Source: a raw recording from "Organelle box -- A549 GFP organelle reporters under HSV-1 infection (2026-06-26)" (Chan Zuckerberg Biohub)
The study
Live A549 human lung adenocarcinoma cells, each well carrying one GFP-tagged organelle marker, are left uninfected or infected with mCherry-tagged herpes simplex virus 1 (HSV-1) at MOI 3 and imaged on a spinning-disk confocal every 3 h.

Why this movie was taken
It is one of 32 infected fields (wells B4 and C4) filmed with this marker, alongside 9 uninfected fields (well A4); it was not chosen for what it shows. This field is from well C4. Four panels show the same field: top left, GFP-tagged ACTB (actin cytoskeleton marker), a maximum projection that may not span the cells' whole depth; top right, label-free phase, one plane; bottom left, the virus's mCherry, which fills infected cells, one plane; bottom right, Hoechst (DNA), one plane. Seven frames, at 0, 3, 6, 9, 12, 15 and 18 h after virus was added; 0.352 µm per pixel. Contrast is fixed, with gamma 0.7 for fluorescence, and the brightest parts can saturate. Bleaching, drift and focus are uncorrected. Cells can move, divide or detach unseen between frames, and fields of one well may overlap.

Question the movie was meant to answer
What, if anything, changes in the actin reporter, cell shape, viral mCherry and DNA stain over 18 h after virus is added, and when?

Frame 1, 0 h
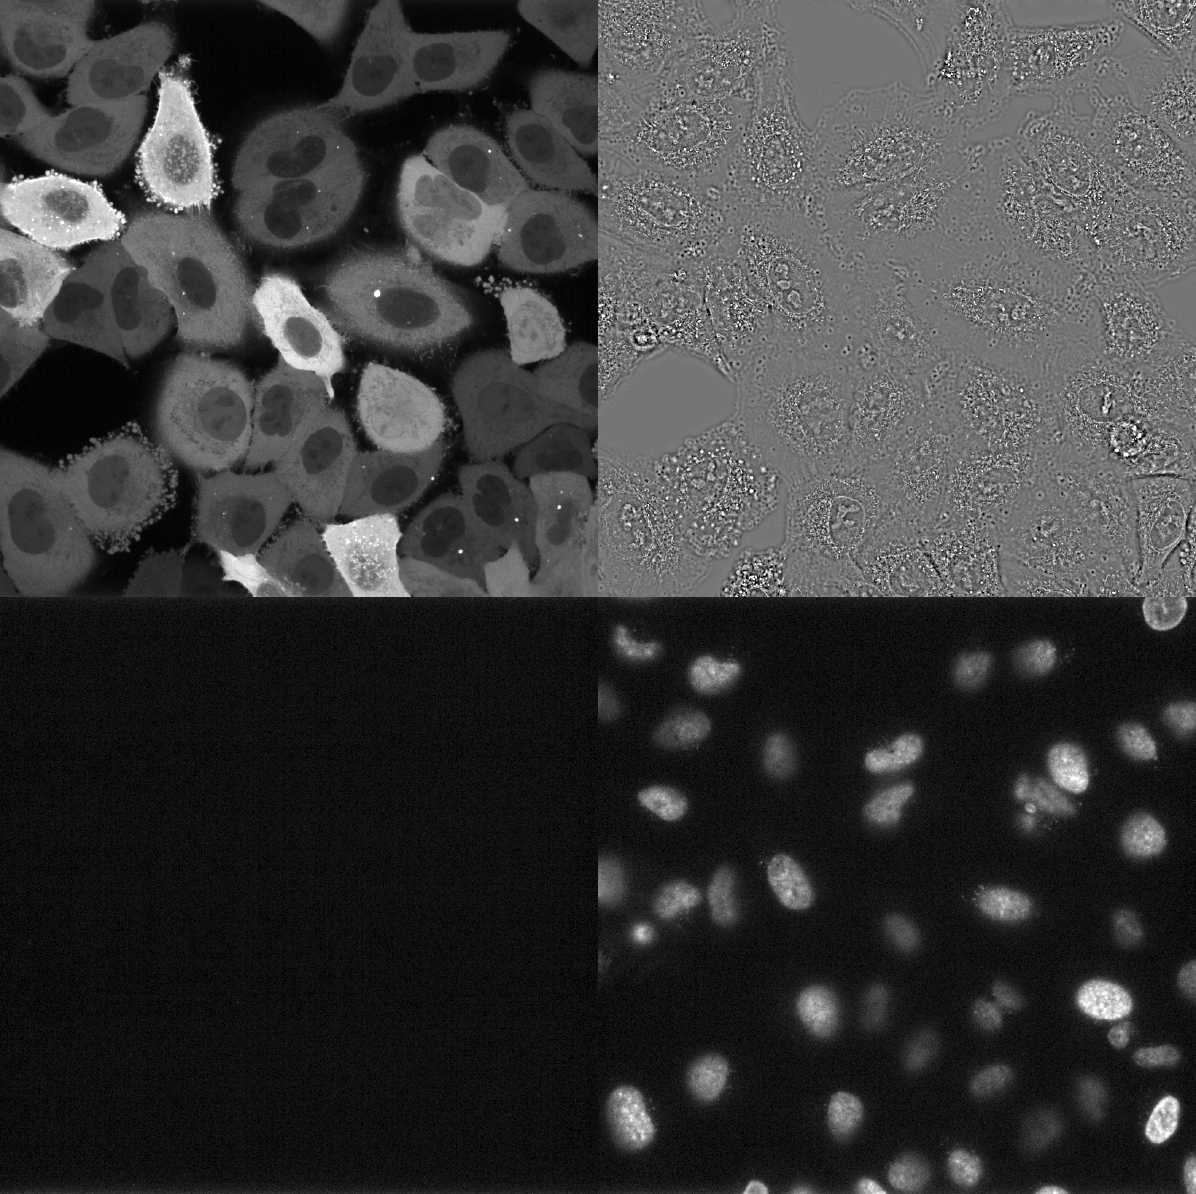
These A549 cells form a patchy epithelial sheet, and each one keeps its shape by balancing cortical actin contraction against adhesion to the dish and to neighbours. Actin cycles between monomers and filaments, and the tagged ACTB reports both pools. Here it fills the cytoplasm fairly evenly, is lower in most nuclei and shows fine edge protrusions but few stress fibres, so much of the signal is probably unpolymerised or in meshwork too fine to resolve. Reporter level varies severalfold between neighbours, so brightness alone says little about how much actin a cell has assembled.

In other work, HSV-1 delivers its genome to the nucleus, expresses genes in a timed cascade and replicates DNA in compartments that push host chromatin aside, while cells often round up. The experiment asks when such changes reach actin, shape and DNA here.

At 0 h no cell shows mCherry, as expected before viral genes have been expressed. Most cells are spread, with oval, textured interphase nuclei; one has a lobed, fragmented nucleus. Several cells already carry rims of small actin-reporter-positive beads, probably blebs or retraction remnants. These, the bright puncta and the odd nucleus are too early to credit to viral gene expression, so they set the baseline.

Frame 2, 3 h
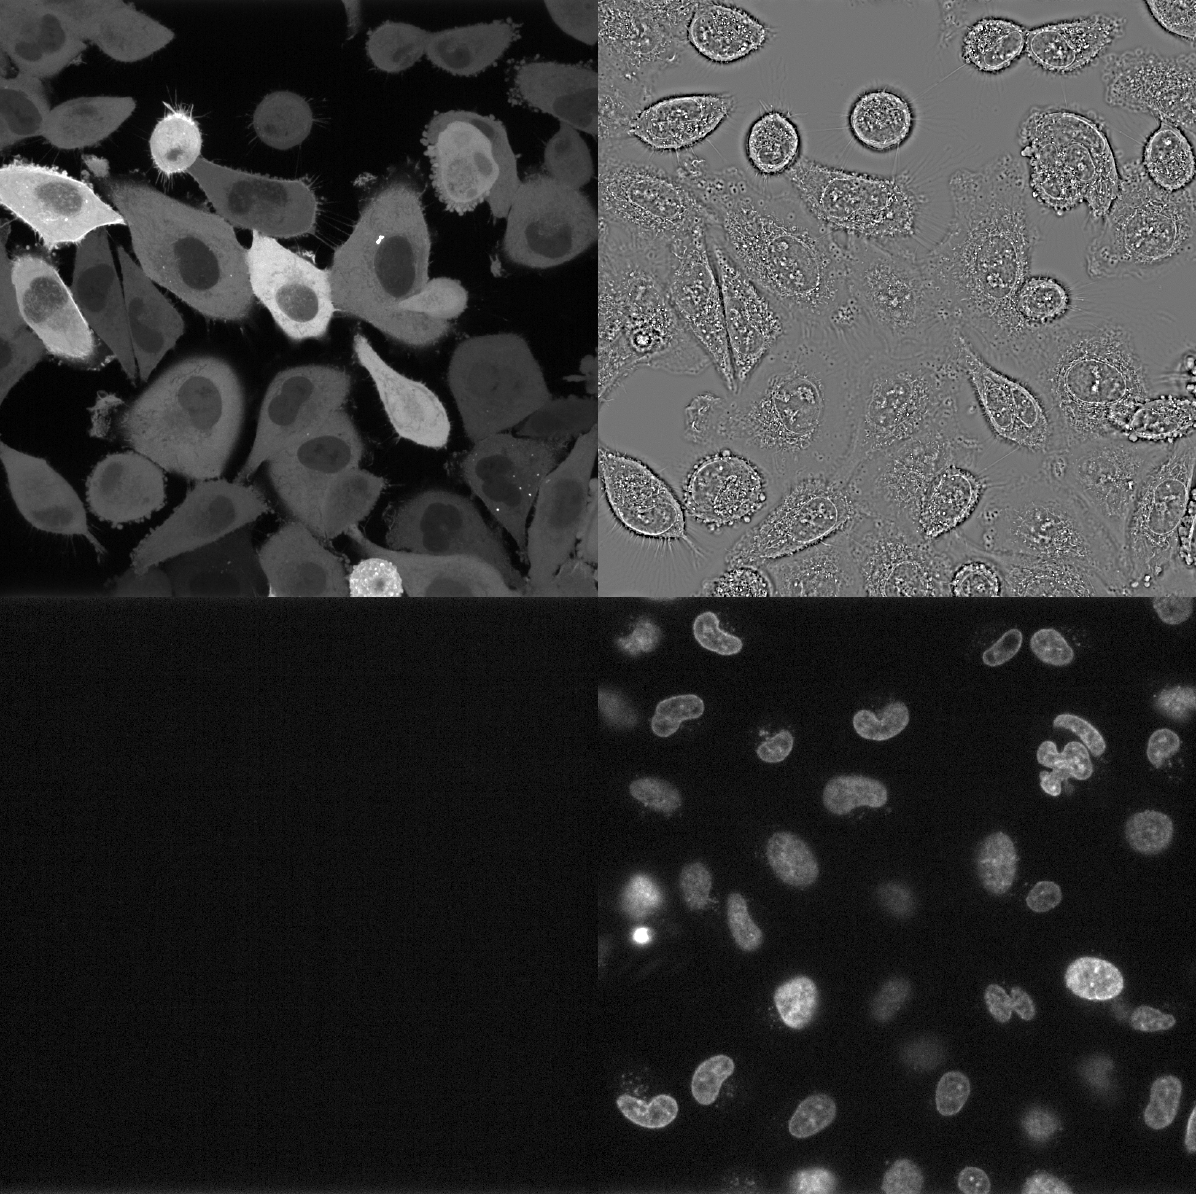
Many cells are pulling in their edges and losing adhesion, so the patchy sheet opens into wider gaps and cell cover falls from about 80% to 65% of the field. Neighbours that stay flat show the response is uneven. Several cells have become compact or spherical, bristling with thin actin-reporter-positive spikes. These are probably retraction fibres, left where the membrane withdrew from points still stuck to the dish. The spheres contain intact, indented nuclei rather than condensed chromosomes, so this is not mitotic rounding. Cortical contraction outweighing weakened adhesion would explain it, though the reporter shows no obvious new stress fibres and cannot measure tension.

Hoechst now outlines the edge of several nuclei, many kidney-shaped. Uninfected nuclei show little such shift at this time, so chromatin may be starting to move outward, but rounding also lifts nuclei and changes the slice imaged.

Still no cell shows mCherry. In other work, HSV-1 immediate-early protein already forms nuclear foci by 2 h (PMC6832731), so undetected early infection could drive the rounding. Three uninfected fields gain cover over the same 3 h, so time and imaging alone do not cause it. Something in the inoculum other than viral gene expression still could.

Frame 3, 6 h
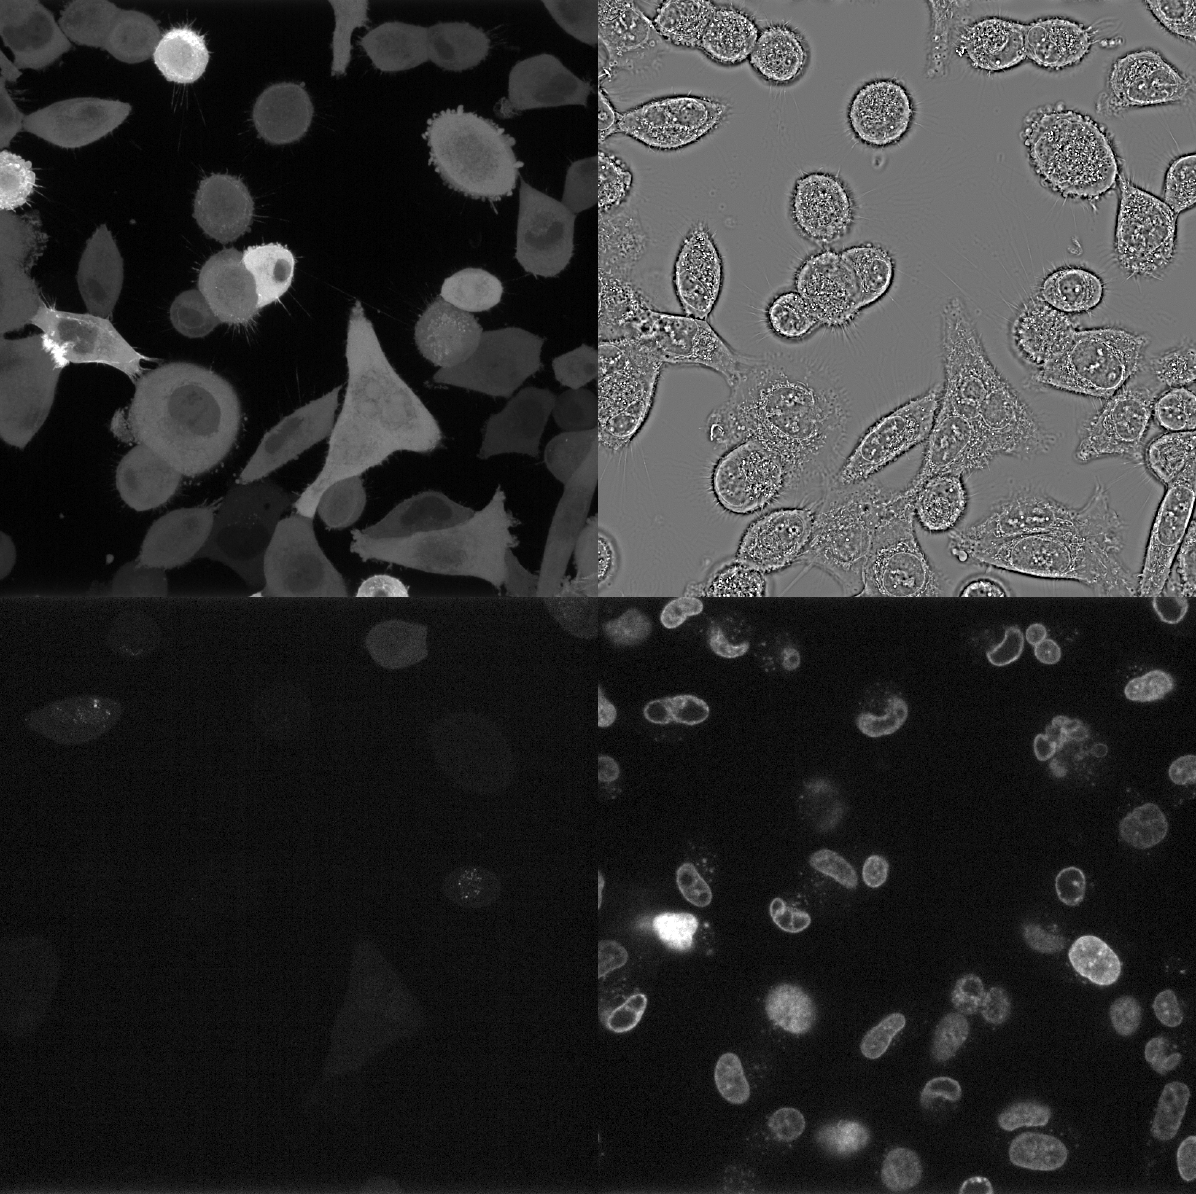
Viral gene expression is now detectable: a few cells show faint mCherry, most clearly a spindle-shaped cell, an oval cell and one of the touching pair near the field's top. All three have hollow nuclei, with Hoechst confined to a rim or bars around dark compartments, a pattern not seen in uninfected fields at 6 h. The compartments are probably viral replication compartments, though the stain cannot show viral DNA. Similar nuclei in cells without obvious mCherry suggest that reporter build-up lags. mCherry puncta in the oval cell and the largest one in the spindle lie over the nuclei, so they are probably nuclear assemblies of viral protein.

Retraction has advanced, leaving clumped spheres tethered by thin actin-positive fibres, and cell cover is down to about 46%. Many spheres lack mCherry, so rounding does not track reporter level.

Some infected cells have probably already fused. The mCherry-positive triangular cell has three nuclei and an actin-reporter level between those of the bright tear-drop cell and the dimmer neighbours seen there at 3 h. The large upper-right cell likewise replaces a bright cell wrapped by a dim one. Overlap or unseen movement could mimic this. One mCherry-negative cell combines very bright DNA with a ragged actin-rich edge, perhaps reflecting stress or death.

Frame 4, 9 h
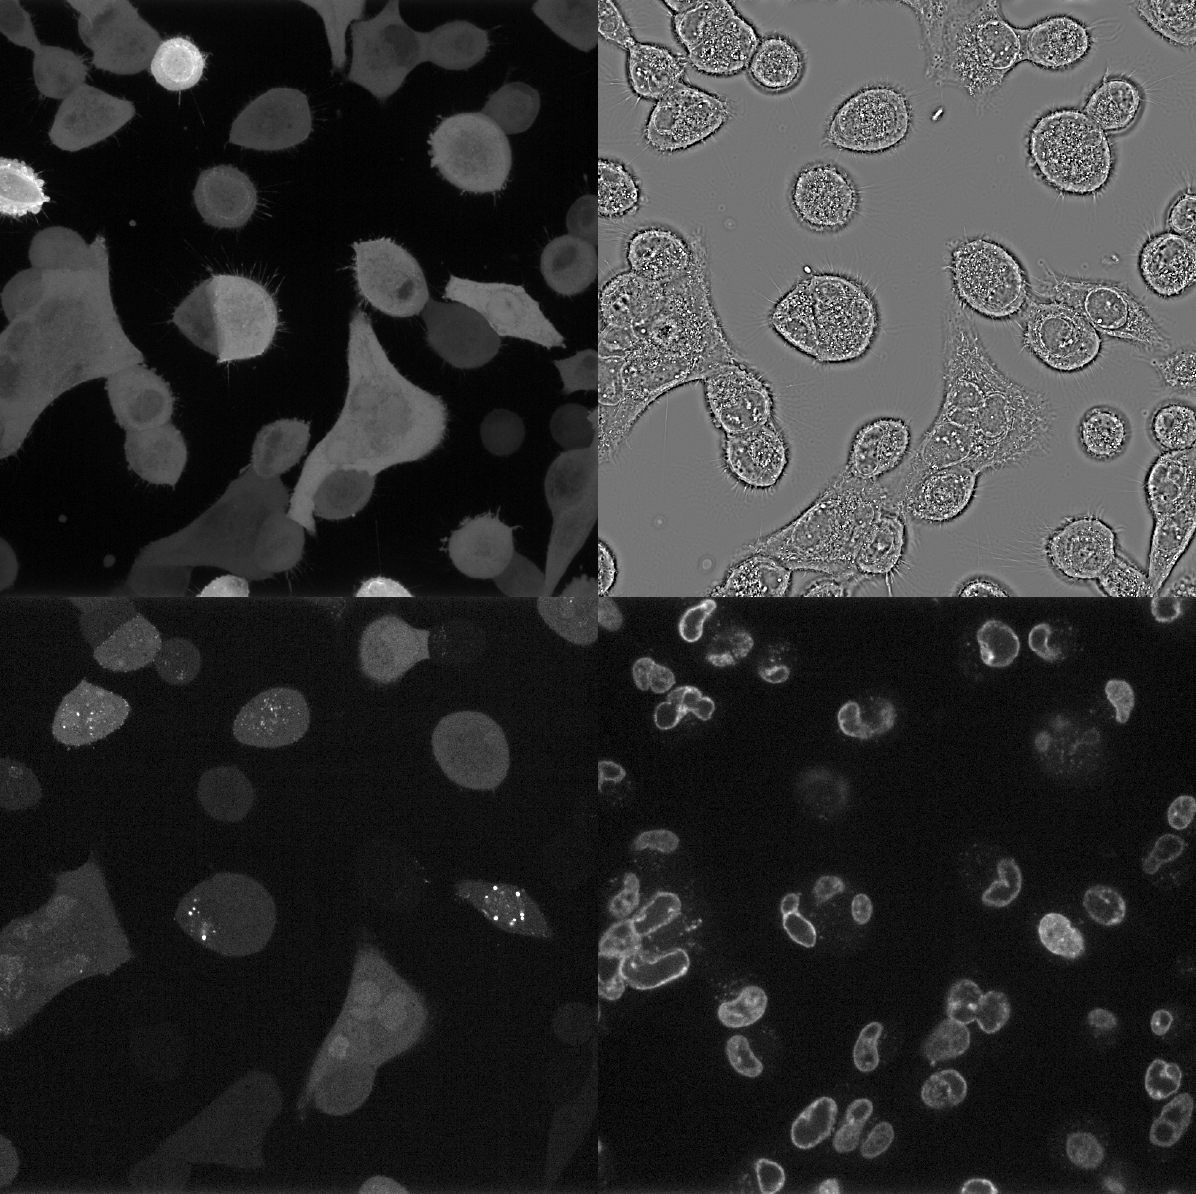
Viral gene expression is now widespread: the mCherry-positive area has risen about fourfold, to roughly 28% of the field. Most rounded cells and several flat ones have gained mCherry, many probably reporting gene expression already under way before 6 h. Hoechst-rimmed, hollow nuclei are commoner too, as expected if replication compartments are growing. Bright mCherry puncta in several cells lie within the Hoechst-stained nuclei, so much of this clustering is nuclear.

Fusion has probably spread. In the central cluster, the actin-bright cell and its dimmer neighbour have become one body of intermediate reporter level with two nuclei, as if their cytoplasms had mixed. A sharp boundary with the third, dimmer cell suggests a membrane still separates them. On the left, one broad, mCherry-positive sheet now holds at least four nuclei. In other work, HSV-1 glycoproteins can drive such fusion; overlap in projection or movement between frames could mimic it. All three nuclei of the triangular cell now hold more mCherry than its cytoplasm, supporting a shared cytoplasm there.

Retraction continues in other cells, including one dim cell right of centre that has a filled nucleus and no detectable diffuse mCherry. The mCherry-positive oval cell and one of the top pair have flattened again, so rounding is not one-way. The bright-DNA cell is no longer identifiable.

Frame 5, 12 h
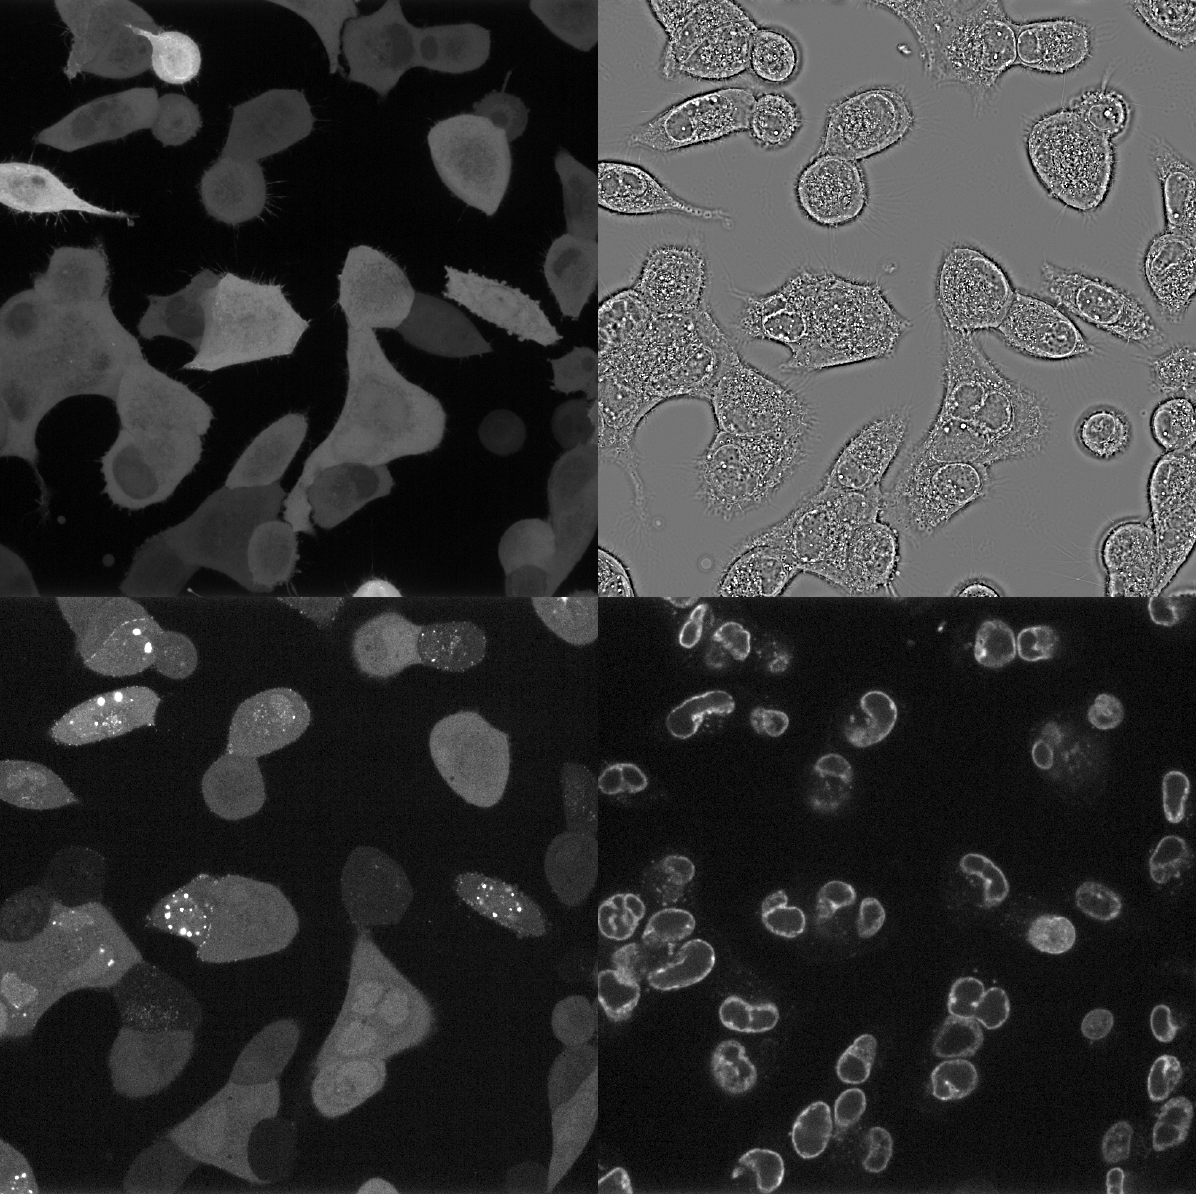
Some infected cells are re-adhering and spreading while viral expression rises, so rounding can reverse and is not simply a step toward death. The recovery is partial: cell cover rises only from about 42% to 46% of the field. The central binucleate body has become angular, the rounded pair beside the left sheet has flattened, and an actin-bright sphere at the left edge has grown a long tail. Probably adhesion and protrusion have recovered against cortical tension. The response is still mixed: the left sheet's lower margin has retracted into an arc, and the former oval cell, now a spindle, has a ragged, actin-positive edge.

mCherry is higher in most cells and has appeared in new ones. Differences in its level still separate the left sheet from its flattened neighbours despite similar actin signal, arguing against fusion there. Two-thirds of the large puncta lie within nuclei, so they are probably nuclear assemblies of viral protein. Beaded mCherry lines mark two cell contacts, at upper left and between the central body and its third cell, possibly viral protein gathering at junctions.

Hollow, Hoechst-rimmed nuclei now predominate, and nuclei have enlarged, with median cross-section up from about 127 to 170 µm². In other work, infected nuclei likewise enlarged at 12 h but not at 4 or 8 h (PMC6832731), consistent with growing replication compartments.

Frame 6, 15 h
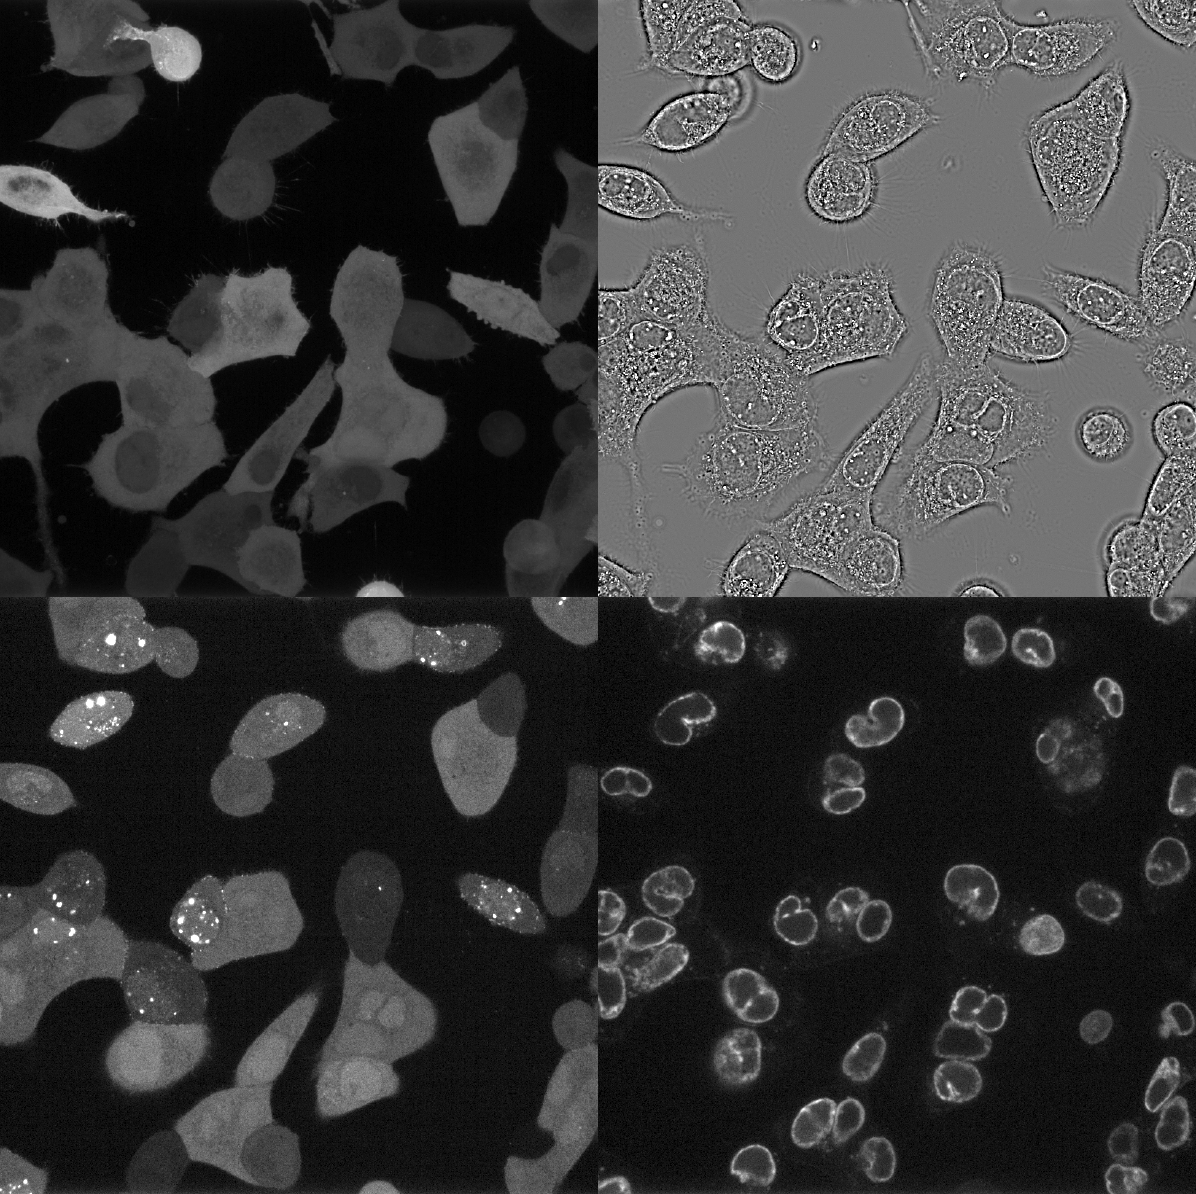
Infected cells keep spreading as viral expression climbs, so the partial recovery of adhesion has held. The oval cell below centre has stretched into a spindle, and the small rounded cell beside the large upper-right one has flattened and now shows faint mCherry, though the single plane may have missed it while it was rounded. By contrast, the round cell beside the upper-left spindle is lifting off, blurred in phase with its nucleus gone from the plane. The actin reporter still shows no new stress fibres.

mCherry rises sharply in the left cluster's lower cell, highest in its nucleus. Puncta enlarge in several dim cells, most of the large ones within nuclei, as expected if viral protein accumulates there. Sharp mCherry steps persist at many contacts, so fusion is not general. The beaded line at the upper-left contact has gone, but phase still shows a boundary there, so remodelling or focus is likelier than fusion. The beaded line beside the central body persists.

Many nuclei are larger, rounder and hollower, with median cross-section now about 190 µm², consistent with larger replication compartments. Two cells without visible mCherry, an oval one right of centre and an isolated sphere, retain filled nuclei, which supports linking chromatin displacement to infection.

